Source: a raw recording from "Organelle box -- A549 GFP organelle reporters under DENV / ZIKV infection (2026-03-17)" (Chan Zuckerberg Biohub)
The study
Live A549 human lung adenocarcinoma cells, each well carrying one GFP-tagged organelle marker (NPM1, H2BC21, ACTB, SLC3A2 or G3BP1), were imaged every 6 h in two uninfected wells, a Dengue-virus well and a Zika-virus well, to build a collection of organelle reporters under infection. Nobody chose this recording for what it shows; it may be uneventful.

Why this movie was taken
It is one of 9 fields with this marker from Zika well D5; fields of one well may overlap and are not independent replicates. Left: GFP-tagged G3BP1, a stress-granule marker (spinning-disk confocal, maximum projection that may miss part of the cell depth; gamma 0.7, brightest parts can saturate). Right: label-free phase, one plane, reconstructed from brightfield. Five frames at 0, 6, 12, 18 and 24 h after the first frame; filming began a few hours after virus was added (exact delay and dose not given). 0.353 µm per pixel, so each panel is about 210 µm wide. No channel reports which cells are infected. Cells can move, divide or detach unseen between frames. Contrast is fixed; bleaching, drift and focus are uncorrected.

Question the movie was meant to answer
Does the distribution or brightness of GFP-G3BP1, or the cells' number and shape, change over 24 h in the Zika well, and does any change differ from the uninfected wells?

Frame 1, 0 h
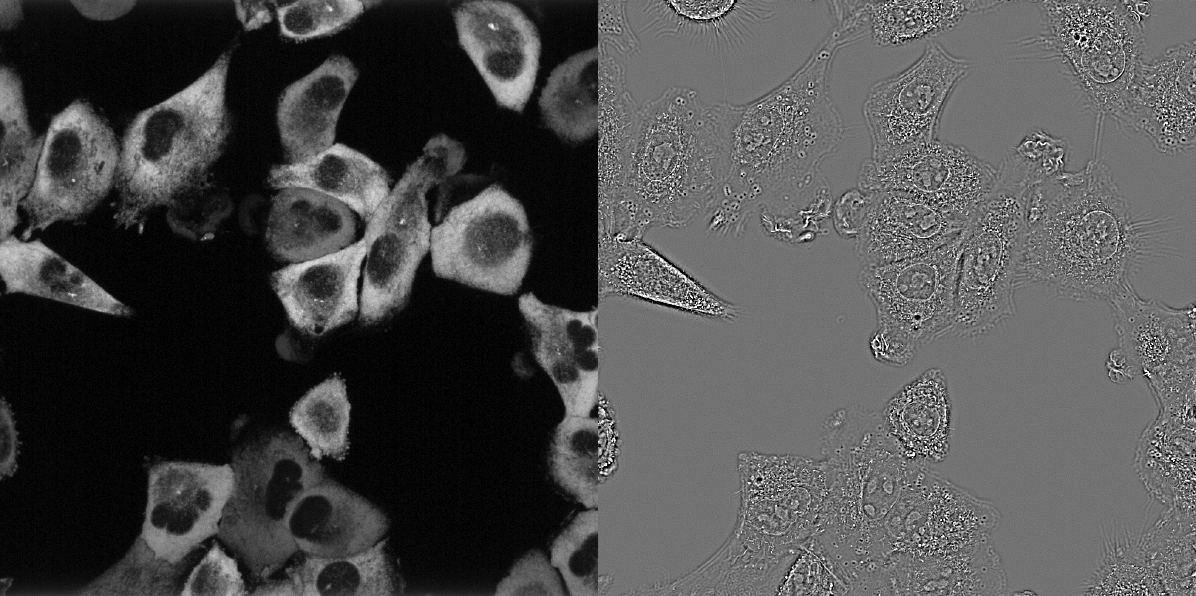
These A549 lung epithelial cells carry GFP-tagged G3BP1, an RNA-binding protein that normally stays dispersed in the cytoplasm. When stress kinases such as PKR phosphorylate eIF2α and translation initiation stalls, ribosomes run off and release mRNAs that G3BP1 crosslinks into stress granules. Zika virus translates and copies its RNA on remodelled ER, producing double-stranded RNA that PKR can sense; in other studies the virus nonetheless limits granule assembly and uses G3BP1 to support replication. The recording therefore asks whether G3BP1 condenses, relocates or stays dispersed as infection proceeds, and whether the cells survive.

At this point, a few hours after virus addition, most cells show no sign of a stress-granule response: G3BP1 fills the cytoplasm and is largely excluded from the nuclei. A few cells hold one or a few small bright puncta beside the nucleus, too few for a typical full response; they could be small granules, protein aggregates or lysosomal material. Signal differs between neighbours, probably through unequal reporter expression, and some nuclei are lobed. Most cells are spread and attached, some with retraction fibres, while a few shrivelled, dim bodies are probably dying cells or fragments. Nothing here identifies infected cells.

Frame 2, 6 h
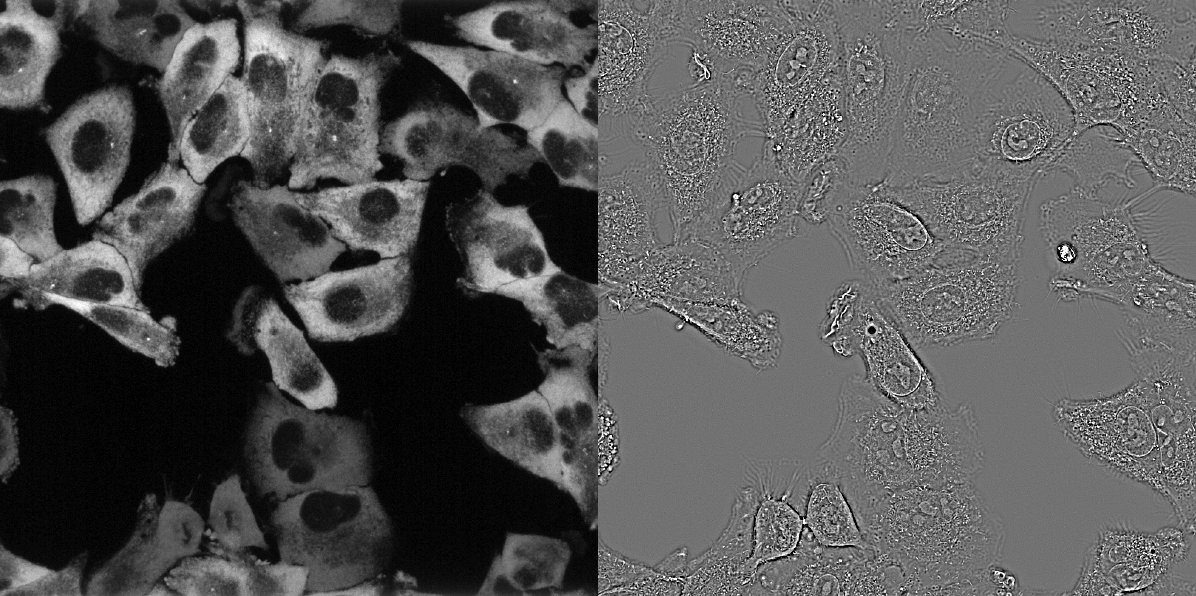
The cells are still not mounting a detectable stress-granule response: G3BP1 remains dispersed through the cytoplasm and dim in the nuclei, with no cell showing the many scattered granules expected if stalled translation were releasing mRNA in bulk. Several cells hold one or two puncta beside the nucleus, much as before. That sparse pattern fits a standing perinuclear aggregate or lysosomal material better than a building response, although granules that formed and dissolved between frames would be missed. Infection may be absent, too early, or suppressing assembly; this field cannot separate these.

The cells are motile and healthy enough to spread. The upper cluster has rearranged into a broader sheet with close cell-cell borders, probably through migration, with some division. Below it, two small, dim neighbours joined at a narrow point resemble recently divided daughters, though the division was not seen. One elongated cell has a knobbly, bleb-like end, possibly a retracting edge, but there is no widespread rounding or loss of cells.

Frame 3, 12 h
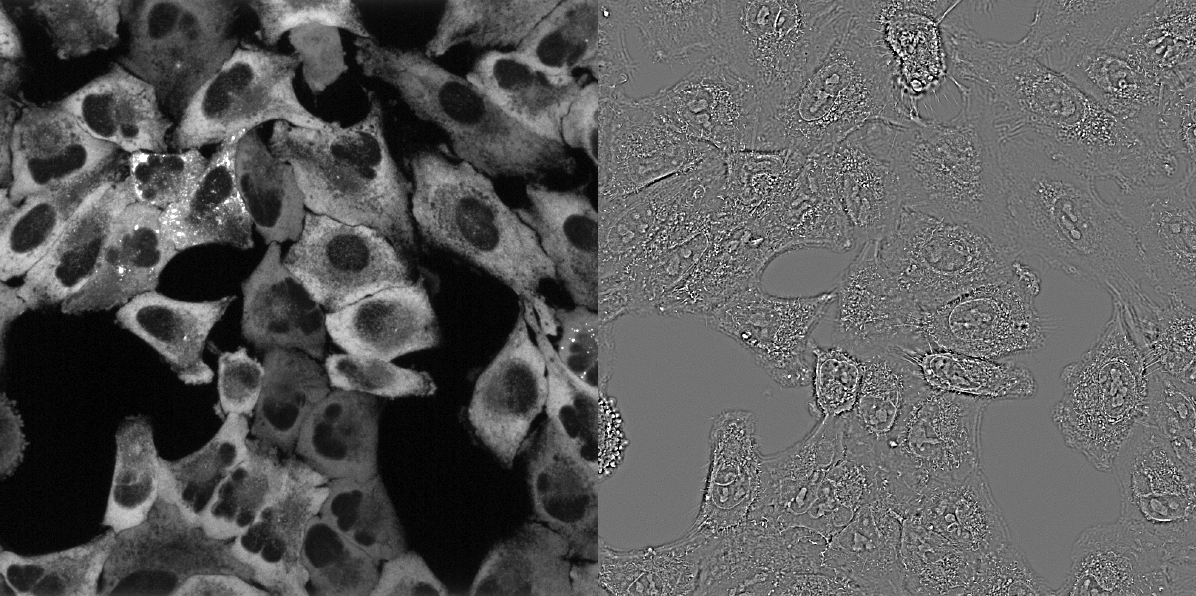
A few cells have now switched into what looks like a double-stranded-RNA or stress response while their neighbours have not. In three touching cells of the upper-left sheet, two strongly and one weakly, G3BP1 has gathered into cytoplasmic puncta of mixed size, and a cell at the right edge also holds several around its nucleus. These far exceed the one or two perinuclear specks seen earlier. A dispersed G3BP1 pool remains and the nuclei of the two strongest responders stay dark, so condensation is partial and confined to the cytoplasm.

Such cell-by-cell onset fits individual cells crossing a sensing threshold for viral double-stranded RNA; the clustering could reflect local viral spread or shared lineage. Which pathway condensed G3BP1 is open. PKR and eIF2α phosphorylation build classical stress granules, but in wild-type A549 cells given synthetic double-stranded RNA, RNase L degrades mRNA and only small, round G3BP1 bodies form, without needing PKR [PMC7008361]. The irregular, crowded puncta in the two strongest cells do not look typical of those bodies. Non-viral stress remains possible without an infection marker. Cells without puncta may be uninfected, earlier in infection or suppressing assembly.

The responding cells remain spread and attached, and the sheet has become more crowded, so the response is not accompanied by widespread death.

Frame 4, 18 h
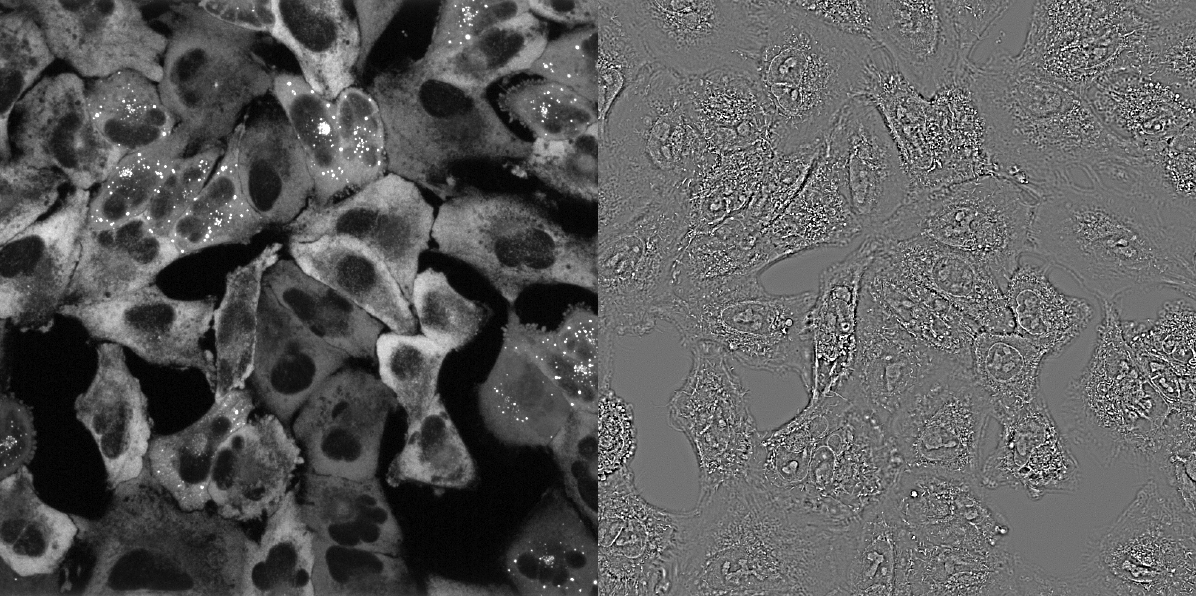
The granule response is spreading to more cells. At 12 h G3BP1 had condensed in one group of three and a cell at the right edge; now bright puncta, about four times as many as then, fill cells in several separate patches, including the upper-left sheet, a touching pair at top centre and cells along the right side, with others at the left and lower edges. A cell of the lower-centre group, dispersed at 12 h, now holds fine puncta. Most cells between them keep dispersed G3BP1, as expected if each cell crosses a double-stranded-RNA sensing threshold on its own schedule as virus replicates, though infection remains unconfirmed.

The puncta are mostly small (about 1 µm, near the limit of this image), round and separate, with some clustered beside the nucleus, unlike the irregular, crowded puncta of the two strongest 12 h cells. Nuclei in these cells stand out less: the nuclear G3BP1 signal relative to cytoplasm is roughly twice that of puncta-free neighbours. The surrounding cytoplasm is not dimmer, so depletion of the cytoplasmic pool does not explain this; G3BP1 may enter the nucleus, or a thicker cell may project cytoplasm over it. Small round puncta would suit RNase L-dependent bodies [PMC7008361]. The nuclear signal is weaker evidence, because the protein shown to move into nuclei on RNase L activation is PABPC. Classical stress granules remain possible.

Some responding cells have fringed edges, perhaps from retraction, yet most stay attached, so the response has not brought widespread death.

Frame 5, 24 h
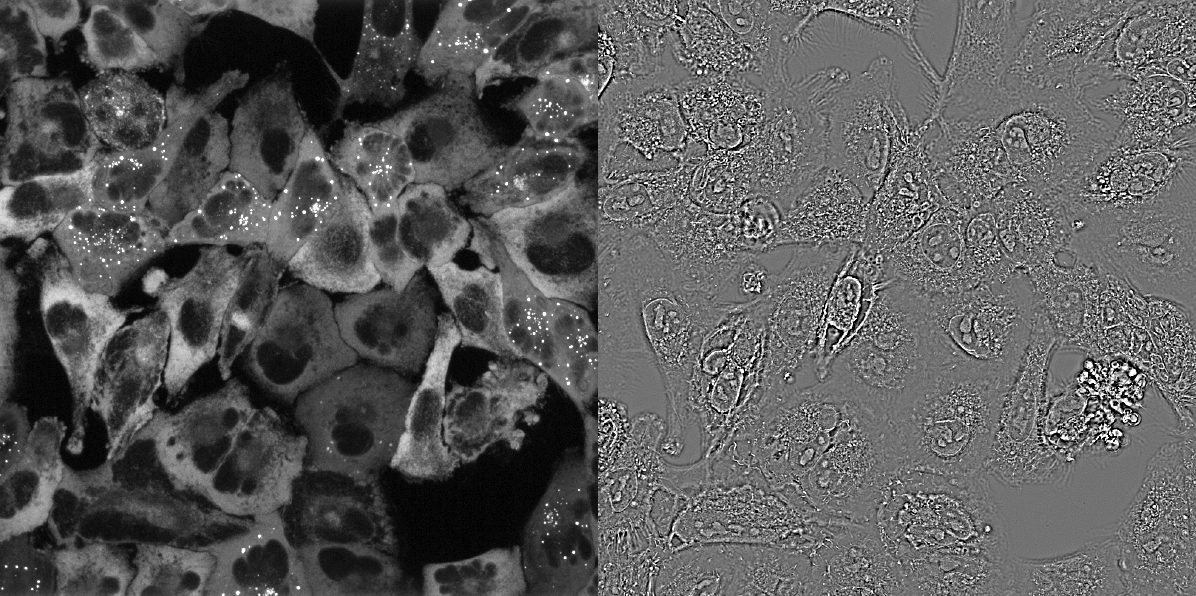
The granule response is still growing modestly, but not in every cell. Bright puncta are about a third more numerous than at 18 h, in patches across the upper sheet, along the right side and at the lower edge, where a cell with a lobed nucleus that looked diffuse at 18 h now holds them. Conversely, a lower-centre cell recognisable by its nucleus and round satellite, punctate at 18 h, is diffuse again, so condensation can reverse within 6 h. The touching pair at top centre has moved or separated; a cell with a similar elongated nucleus now sits lower in the sheet with its puncta. Ongoing double-stranded-RNA sensing could sustain the response, with granules lasting or being rebuilt between frames.

Several puncta-free cells, including the one that lost its puncta, have kidney-shaped or lobed nuclei around a rounded zone of intermediate G3BP1 signal. In other cells, Zika gathers remodelled ER beside the nucleus and makes it bean-shaped [PMC8699624], so these could be infected cells suppressing granule assembly. However, lobed nuclei were present at 0 h, and uninfected A549 cells at 24 h show the same crescents around a similar zone, so the shape does not identify infection.

One cell at lower right is now blebbing heavily, probably dying, with G3BP1 still mostly dispersed, while a punctate cell in the upper-left sheet has become round and coarsely granular. Distress is therefore not simply tied to granules, and most cells remain attached.

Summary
G3BP1 normally stays dispersed in the cytoplasm. When translation stalls it can bind released mRNA and condense into stress granules; widespread RNA decay by RNase L can instead produce smaller G3BP1 bodies. Viral double-stranded RNA can trigger both routes, although wild-type A549 cells given synthetic double-stranded RNA form only the RNase L bodies [PMC7008361].

At 0 and 6 h these A549 cells kept G3BP1 dispersed, with only a few perinuclear specks in some cells; uninfected cells carry the same specks. By 12 h, G3BP1 had condensed into many puncta in three touching cells and in one at the right edge. By 18 h several separate patches had responded, and at 24 h bright puncta were about a third more numerous again, across the upper sheet, right side and lower edge, while many neighbours stayed diffuse. At least one cell was punctate at 18 h and diffuse at 24 h, so the response can reverse. Six-hour intervals leave it unknown whether individual granules elsewhere persisted or were renewed.

Meanwhile the cells moved and filled much of the open space, probably through both division and migration. Most stayed attached; one heavily blebbing cell at 24 h was probably dying.

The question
G3BP1 distribution clearly changed, from almost wholly dispersed (0 and 6 h) to punctate in a subset of cells (12 h) and then in several patches (18 and 24 h): bright foci numbered 10, 16, 34, 148 and 201. The change differs from the uninfected wells. In three uninfected fields from two wells the same count stayed between 3 and 24 throughout; one uninfected cell filled with puncta at 18 h, so non-viral stress can do this but rarely did. A second field of the Zika well also began at 12 h (43 foci) and reached about 100, and a Dengue field rose later (70 at 18 h, 143 at 24 h). This supports an effect of infection, but there is one well per virus and no infection marker.

Brightness gives no such contrast: typical G3BP1 signal fell about 15% here, while uninfected fields ranged from a similar or larger fall to a slight rise. Nor does spreading: cells covered about 40% of the field at first and 80% at 24 h, much like the uninfected fields (about 35 to 77%). The other Zika field stayed near half covered and contained more rounded or blebbing cells, so this field may understate cell loss.

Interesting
1. Late puncta are small, round and separate, and the nuclei of those cells hold about 1.7 to 2 times the relative G3BP1 signal of puncta-free neighbours (18 and 24 h), without dimmer cytoplasm. Two of the 12 h cells instead had irregular puncta and dark nuclei, so two kinds of condensate may be present. RNase L bodies are a plausible reading of the round ones, with moderate confidence; the nuclear signal could be real entry or cytoplasm projected over the nucleus. Test with RNase L and PKR knockouts, PABPC and poly(A) RNA staining, single optical sections, and cycloheximide, which should dissolve classical granules but not RNase L bodies.

2. Responding cells often touch (12 to 24 h), yet one reverted to diffuse G3BP1 beside a neighbour that never responded in the frames. The cause of clustering is unknown: local viral spread, shared lineage or chance. Test with faster imaging, lineage tracking and viral-antigen staining, comparing clustering with randomised cell positions.

3. Some puncta-free cells have crescent nuclei around a rounded perinuclear zone at 24 h. The same shapes occur in uninfected wells, so they cannot by themselves mark infected cells suppressing granules; confidence in that idea is low. Test by staining for double-stranded RNA, NS3 and ER, then challenging cells with arsenite to ask whether assembly is blocked.

